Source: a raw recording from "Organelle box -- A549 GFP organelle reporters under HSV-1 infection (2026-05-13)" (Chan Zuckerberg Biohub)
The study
Live A549 human lung adenocarcinoma cells, each well carrying one of eight GFP-tagged organelle markers, were left uninfected or infected with mCherry-tagged herpes simplex virus 1 (HSV-1) at MOI 3, and imaged every 3 h on a spinning-disk confocal.

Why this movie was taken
It is one uninfected control field for the RPL36 marker, for comparison with infected fields from well B5. Four panels show one field: top left, GFP-tagged RPL36 (ribosomes), maximum projection that may not span the whole cell depth; top right, label-free phase reconstructed from brightfield, one plane; bottom left, the virus's mCherry channel, which reports infected cells, one plane; bottom right, Hoechst (DNA), one plane. There are 8 frames, at 0 to 21 h after virus was added to the infected wells; 0.352 µm per pixel. Contrast is fixed across the set, with gamma 0.7; the brightest parts can saturate. Nothing was added to correct bleaching, drift or focus. Cells can move, divide or detach unseen between frames. Fields of one well may overlap and are not independent replicates.

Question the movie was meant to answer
Without virus, how do the cells, their RPL36 signal and their nuclei look over 21 h, and what, if anything, changes?

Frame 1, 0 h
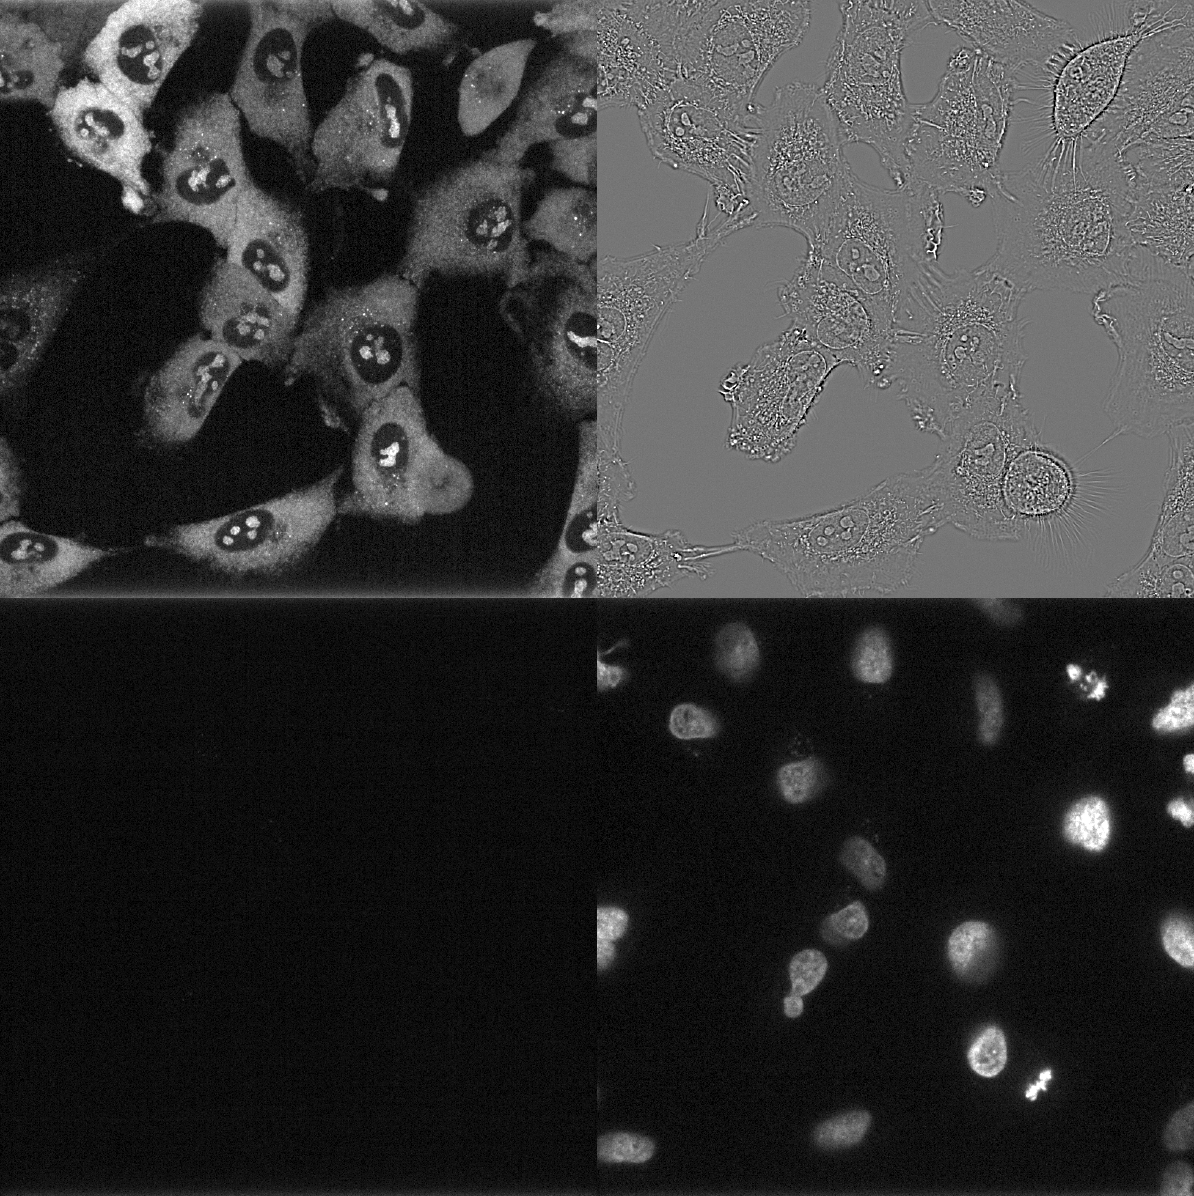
These are A549 lung adenocarcinoma cells making new ribosomes, and GFP-tagged RPL36 marks both ends of that assembly line. RPL36, a large-subunit protein, is known to be made in the cytoplasm, imported into the nucleus and built onto rRNA in nucleoli; finished subunits are then exported to translate mRNA. The steady-state pattern fits: the marker fills the cytoplasm and concentrates in several irregular nucleoli per nucleus, while the nucleoplasm stays dark, as expected if free protein and subunits pass through quickly. The infected wells ask whether HSV-1, which takes over nuclei and translation, disturbs this arrangement; this field supplies the baseline, and its viral mCherry channel is dark.

The cells are spread, subconfluent and cycling. At least three divisions are under way: a rounded cell held by retraction fibres, with a compact chromosome plate resembling metaphase; a spindle-shaped one near the top with clumped, incompletely aligned chromosomes, probably prometaphase; and, cut by the right edge, two compact chromatin masses on either side of a cell boundary, probably telophase. The first two have lost nucleoli and the dark nuclear compartment, so RPL36 is nearly uniform, consistent with envelope breakdown and rRNA synthesis shutting off; the third has no clear nucleoli yet. Marker brightness varies between cells, probably through expression level and thickness. One interphase nucleus carries a small DNA-containing bud, perhaps from an earlier segregation error, so nuclear irregularity exists here without virus.

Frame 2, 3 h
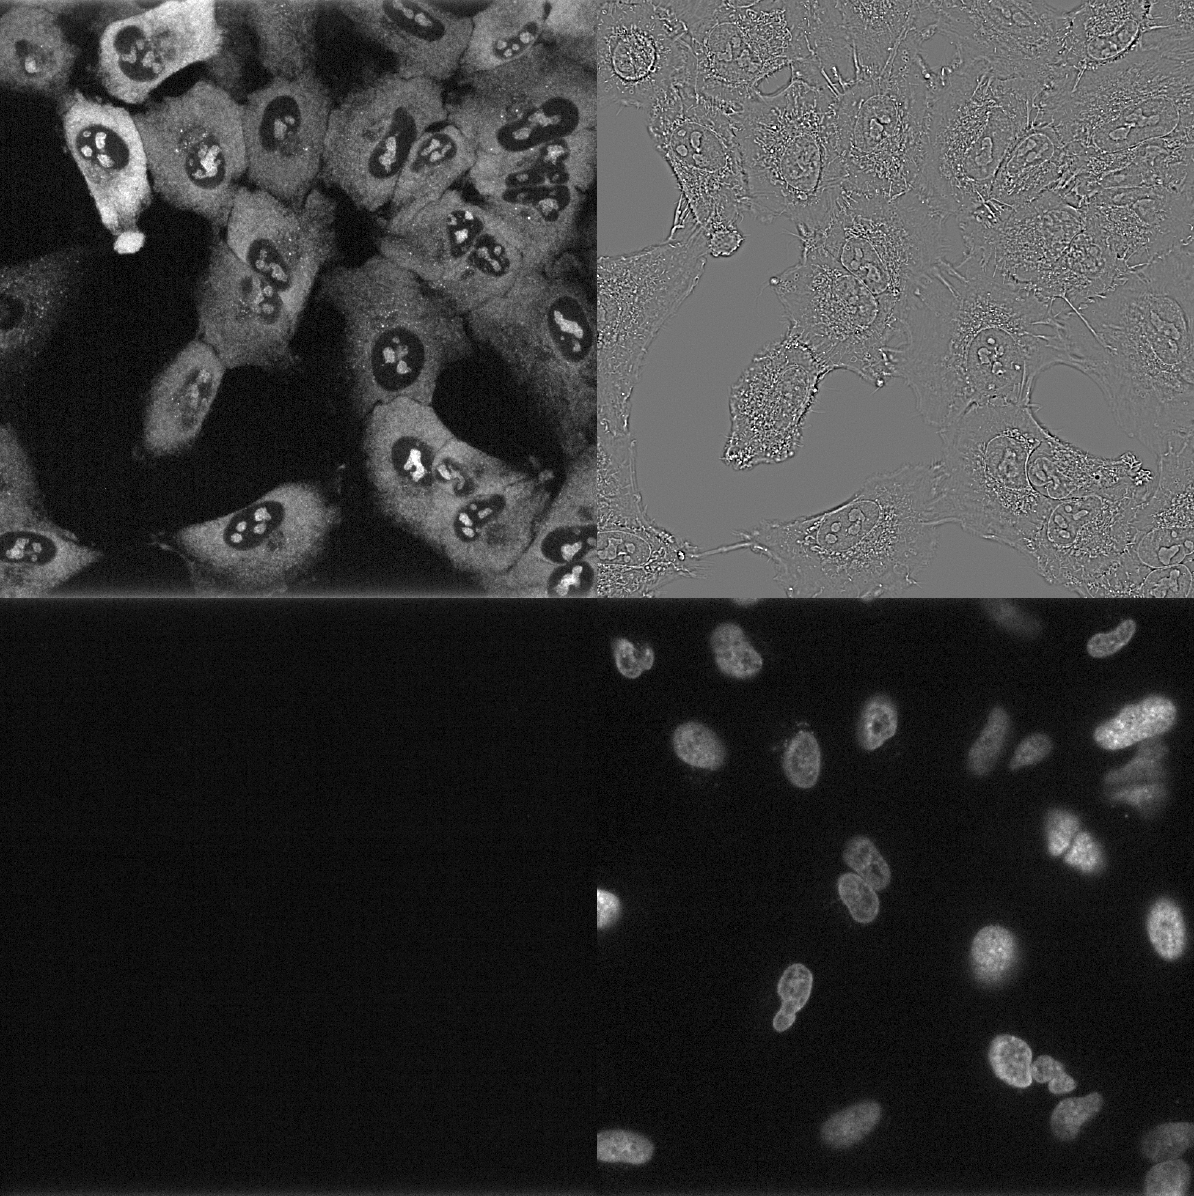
The cells complete mitosis and restart ribosome assembly, showing how quickly the RPL36 pattern rebuilds. Where the rounded metaphase cell stood, two flattened daughters now lie beside the same interphase neighbour. Both have dark nucleoplasm and RPL36-rich nucleoli again, so within 3 h the envelope has resealed and ribosomal protein is accumulating in nucleoli, presumably with renewed rRNA synthesis. The right-edge telophase pair repeats this: two flattened, parallel nuclei there now hold nucleoli. One daughter nucleus of the metaphase cell is small and lobed, perhaps from uneven chromosome segregation or still-incomplete expansion.

The spindle-shaped mitotic cell is also gone; two small, separated nuclei nearby are probably its daughters, though migration makes this pairing uncertain. Just below, the large, strongly Hoechst-stained nucleus has been replaced by two touching nuclei with nucleoli. It was probably in G2 and divided between frames; whether cytokinesis finished is unclear.

Interphase cells keep their RPL36 pattern while spreading and shifting to narrow some gaps. The budded nucleus persists without apparent loss of its cell, and the viral channel stays dark.

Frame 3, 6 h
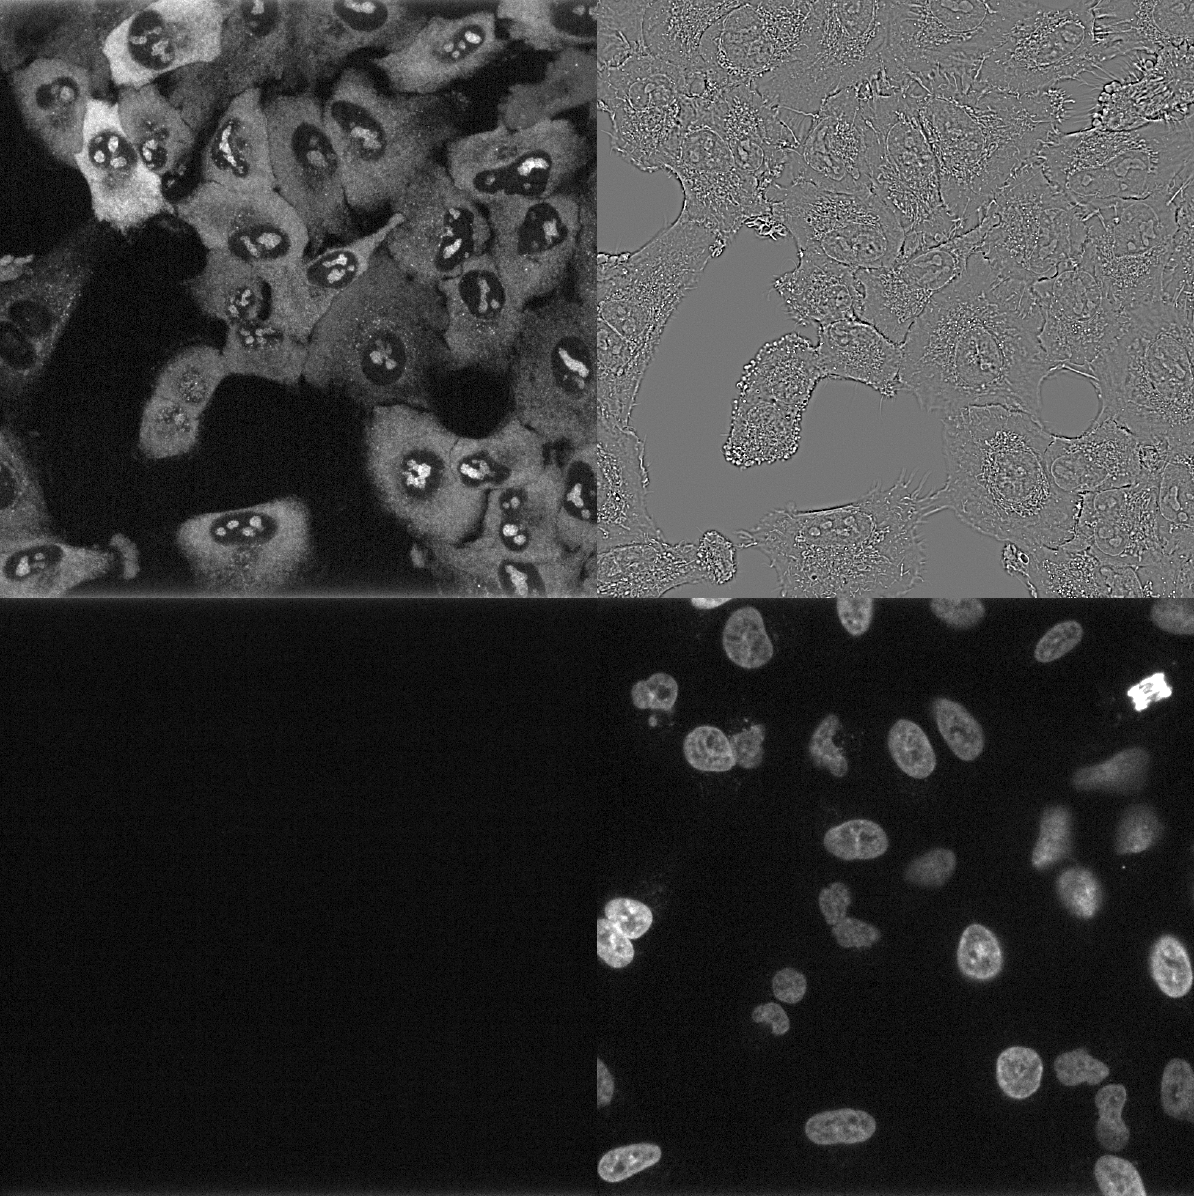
The cells keep proliferating and closing gaps, and a new mitosis appears near the top right. That cell's chromatin has condensed into two parallel masses, suggesting early anaphase, while RPL36 is nearly uniform without nucleoli. It may be the elongated, strongly Hoechst-stained cell seen there at 3 h.

The small lobed daughter nucleus of the first division has enlarged, with clearer dark nucleoplasm around RPL36-rich nucleoli. This supports slow post-mitotic expansion, although it remains lobed. The touching pair at upper right probably separated into neighbouring cells, suggesting completed cytokinesis.

In the central cluster, a close pair of small nuclei carries many small RPL36 foci, probably daughters rebuilding nucleoli after an unseen division.

The budded nucleus is replaced by two separate, similarly sized nuclei within one apparent outline whose margin is blebbed. Its few nucleoli have given way, in both nuclei, to many faint RPL36 foci with hardly any dark nucleoplasm around them, the state expected just after mitosis. An unseen division with cytokinesis not yet complete therefore fits better than separation of the bud. The viral channel stays dark, so these irregularities arise without detectable infection.

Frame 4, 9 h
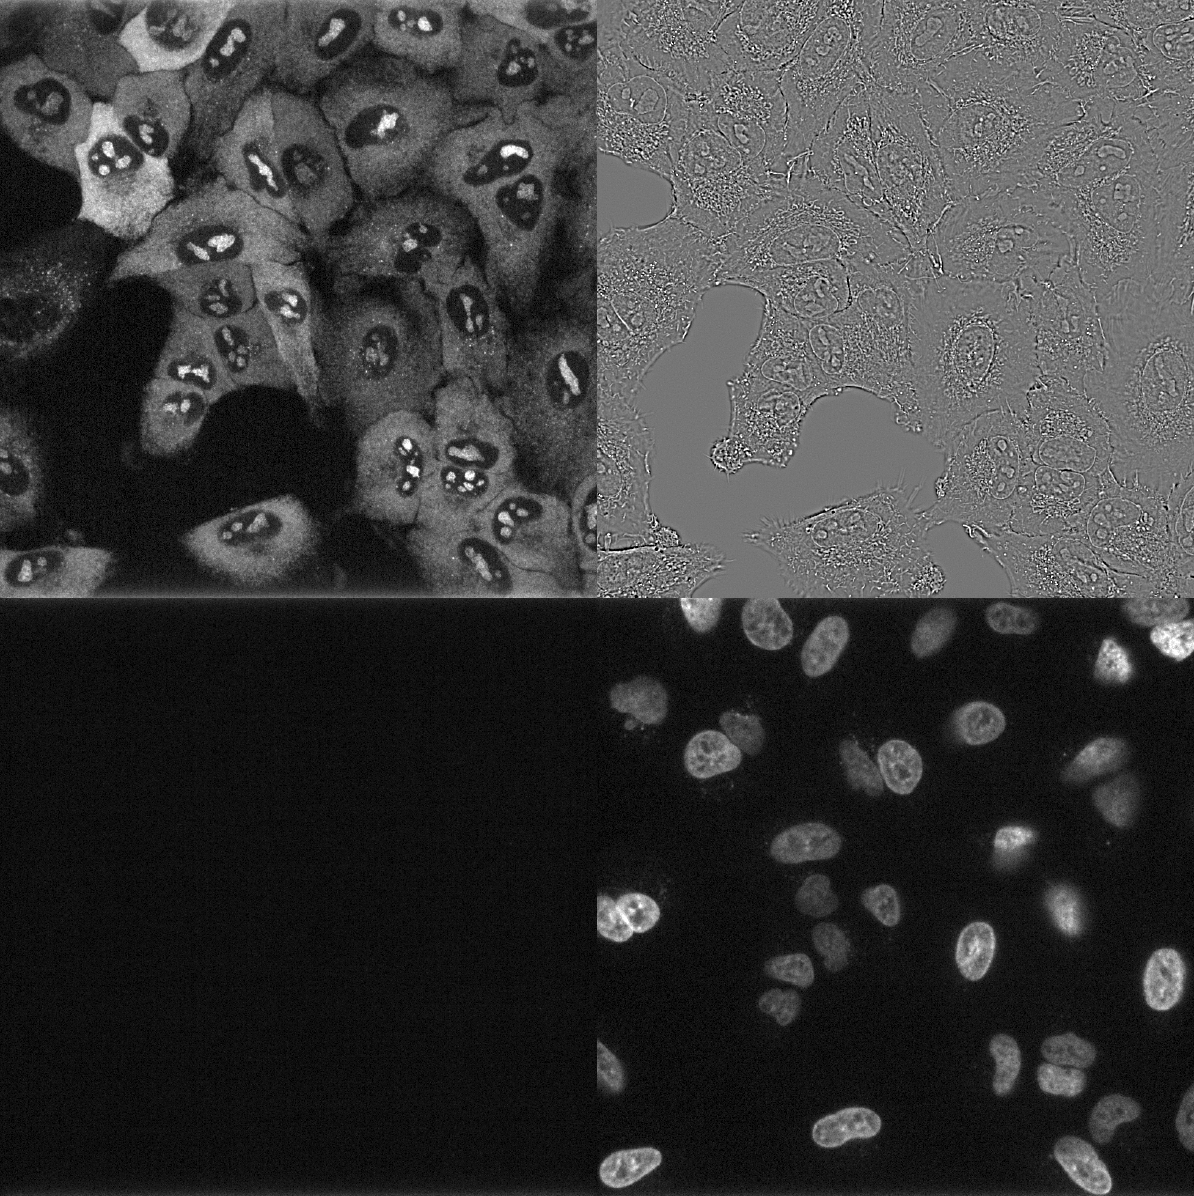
The cells leave mitosis and consolidate their ribosome factories. The anaphase cell near the top right is gone. Two nuclei with strongly stained, mottled chromatin nearby are probably its daughters, and they already have dark nucleoplasm and RPL36-rich nucleoli, repeating the rebuilding within 3 h seen in the first division.

In the central cluster, the pair with many small RPL36 foci now has fewer, larger nucleoli, supporting the post-mitotic reading; in other human cells, nucleoli are known to coalesce like liquid droplets (PMC6879204). The two nuclei that replaced the budded one change together, from faint foci to compact bright nucleoli in darker nucleoplasm. That strengthens the case for an unseen mitosis, though whether cytokinesis finished is unclear.

At lower right, the large round nucleus is gone and the group has gained one nucleus, probably through another division. Two nuclei of similar, stronger Hoechst staining, one on the left of the group and one in a closely apposed pair, are the likelier daughters; the other member of that pair is paler and matches the neighbour already there at 6 h, so the pair need not be sisters. Neighbouring cells have spread over the small round gap above this group. The viral channel remains dark.

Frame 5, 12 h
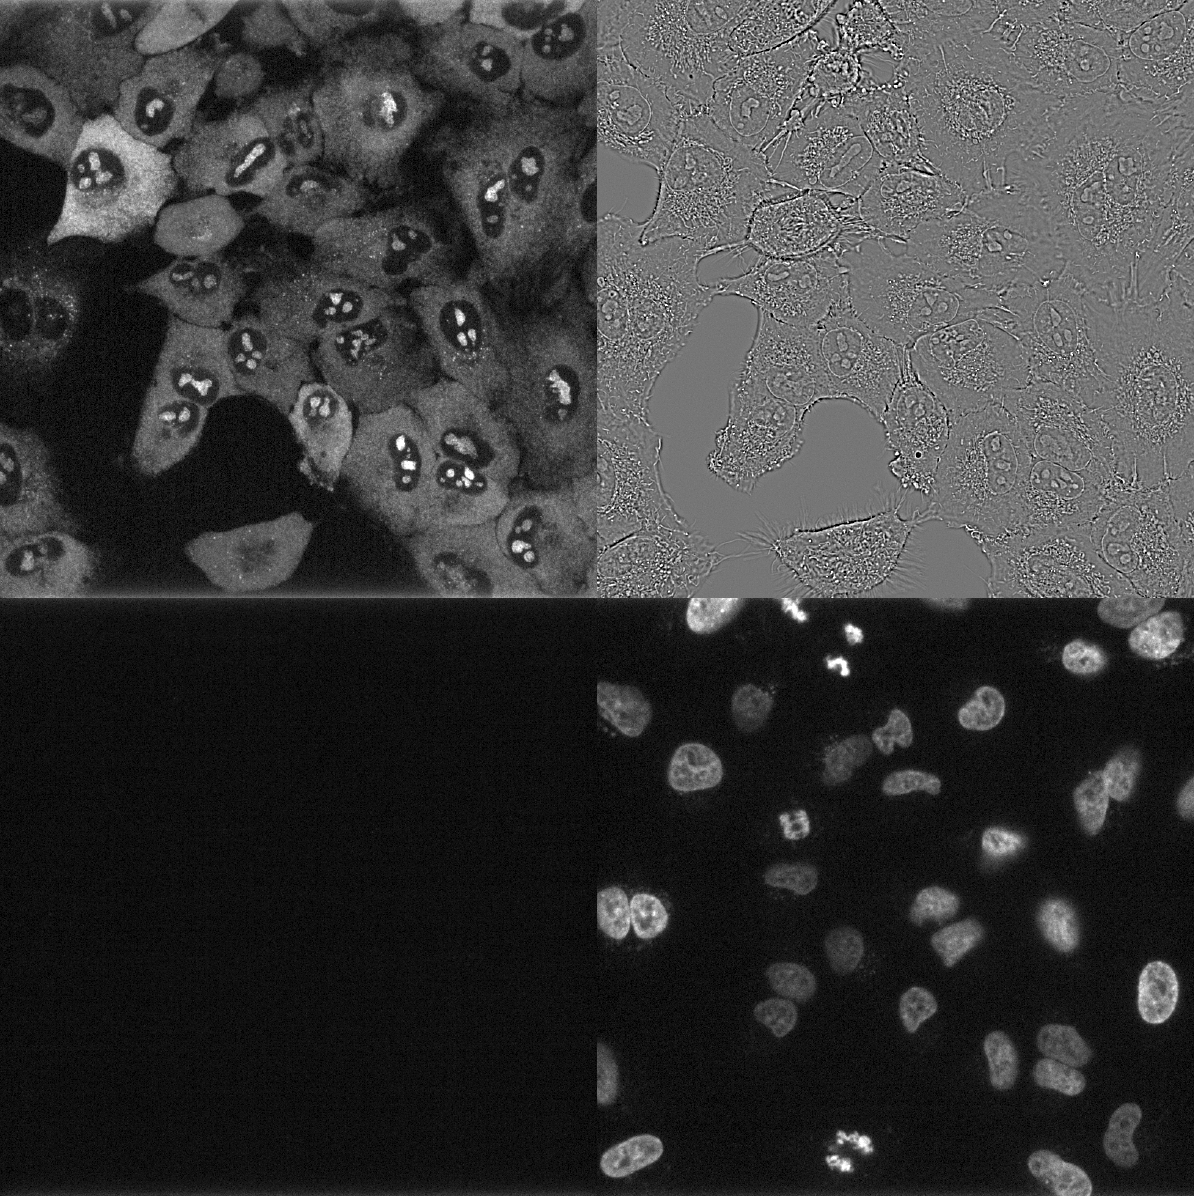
The cells pass through a wave of divisions, showing the nucleolar cycle at several stages at once. The isolated lower cell, interphase with bright nucleoli at 9 h, now holds condensed chromosomes in a ring, consistent with prometaphase, and its RPL36 is nearly uniform. A contracted cell beside the upper gap also lacks nucleoli; its box-shaped chromatin suggests metaphase or early anaphase. At the top edge a bright cell has condensed chromatin, and two compact masses beside it probably mark late anaphase or telophase, although the blebbed outlines leave cell death possible.

The large central nucleus is replaced by two smaller ones with several nucleoli, probably its daughters. Above, the strongly stained nucleus with a faint nucleolus seems to have divided too: two smaller nuclei there still have weak RPL36 foci, as if rebuilding more recently.

The elongated cell bordering the central gap has shortened and migrated downward, while the gap stays open. The viral channel remains dark, so nucleolar loss here reflects mitosis, not detectable infection.

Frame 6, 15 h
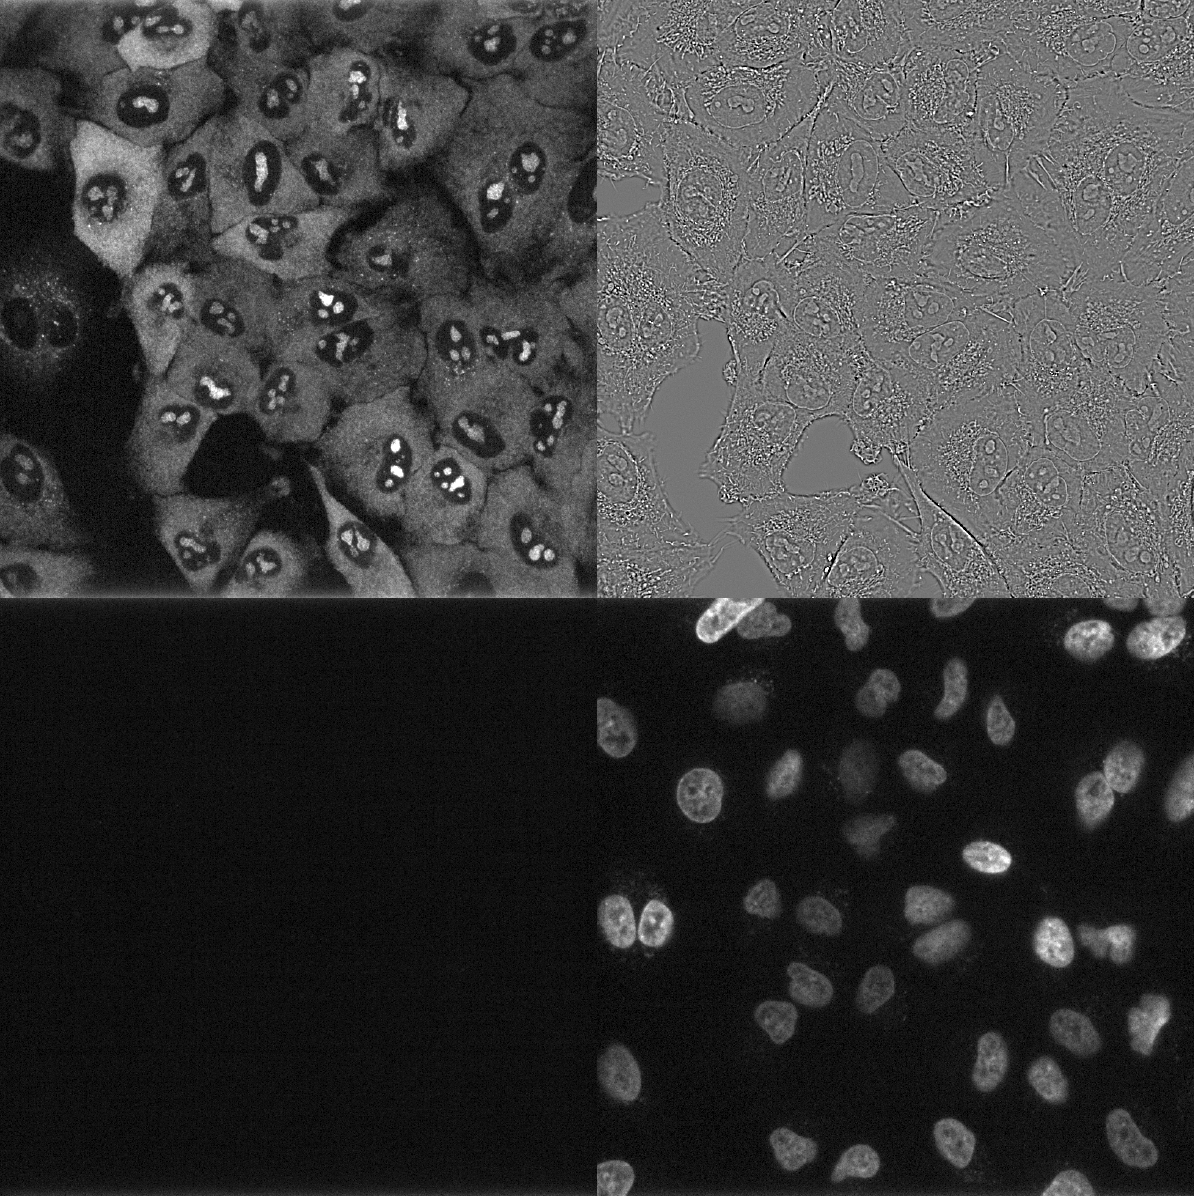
The cells complete the wave of mitoses seen at 12 h, and no condensed mitotic figure remains in view. The isolated prometaphase cell is replaced by two neighbouring daughters with RPL36-rich nucleoli in dark nucleoplasm, so ribosome assembly sites again reform within 3 h. The contracted cell above has also lost its mitotic form; two brighter cells nearby, one with a lobed nucleus, are plausible daughters. At the top edge, spread cells with nucleoli occupy the place of the blebbed ones, favouring mitosis over death, though individual fates are untracked.

At right, two irregular nuclei, both with distinct RPL36-rich nucleoli, replace a large oval one, probably after an unseen division. The closely apposed lower-right nuclei have moved apart, with a boundary now between their cells. One stains about twice as strongly with Hoechst as the other and its cytoplasm carries more RPL36, so they were probably unrelated neighbours rather than a dividing pair.

The new daughters spread and help enclose the central gap. The bright cell beside it has probably crawled away downward, now stretched with a thin tail pointing back. The viral channel stays dark.

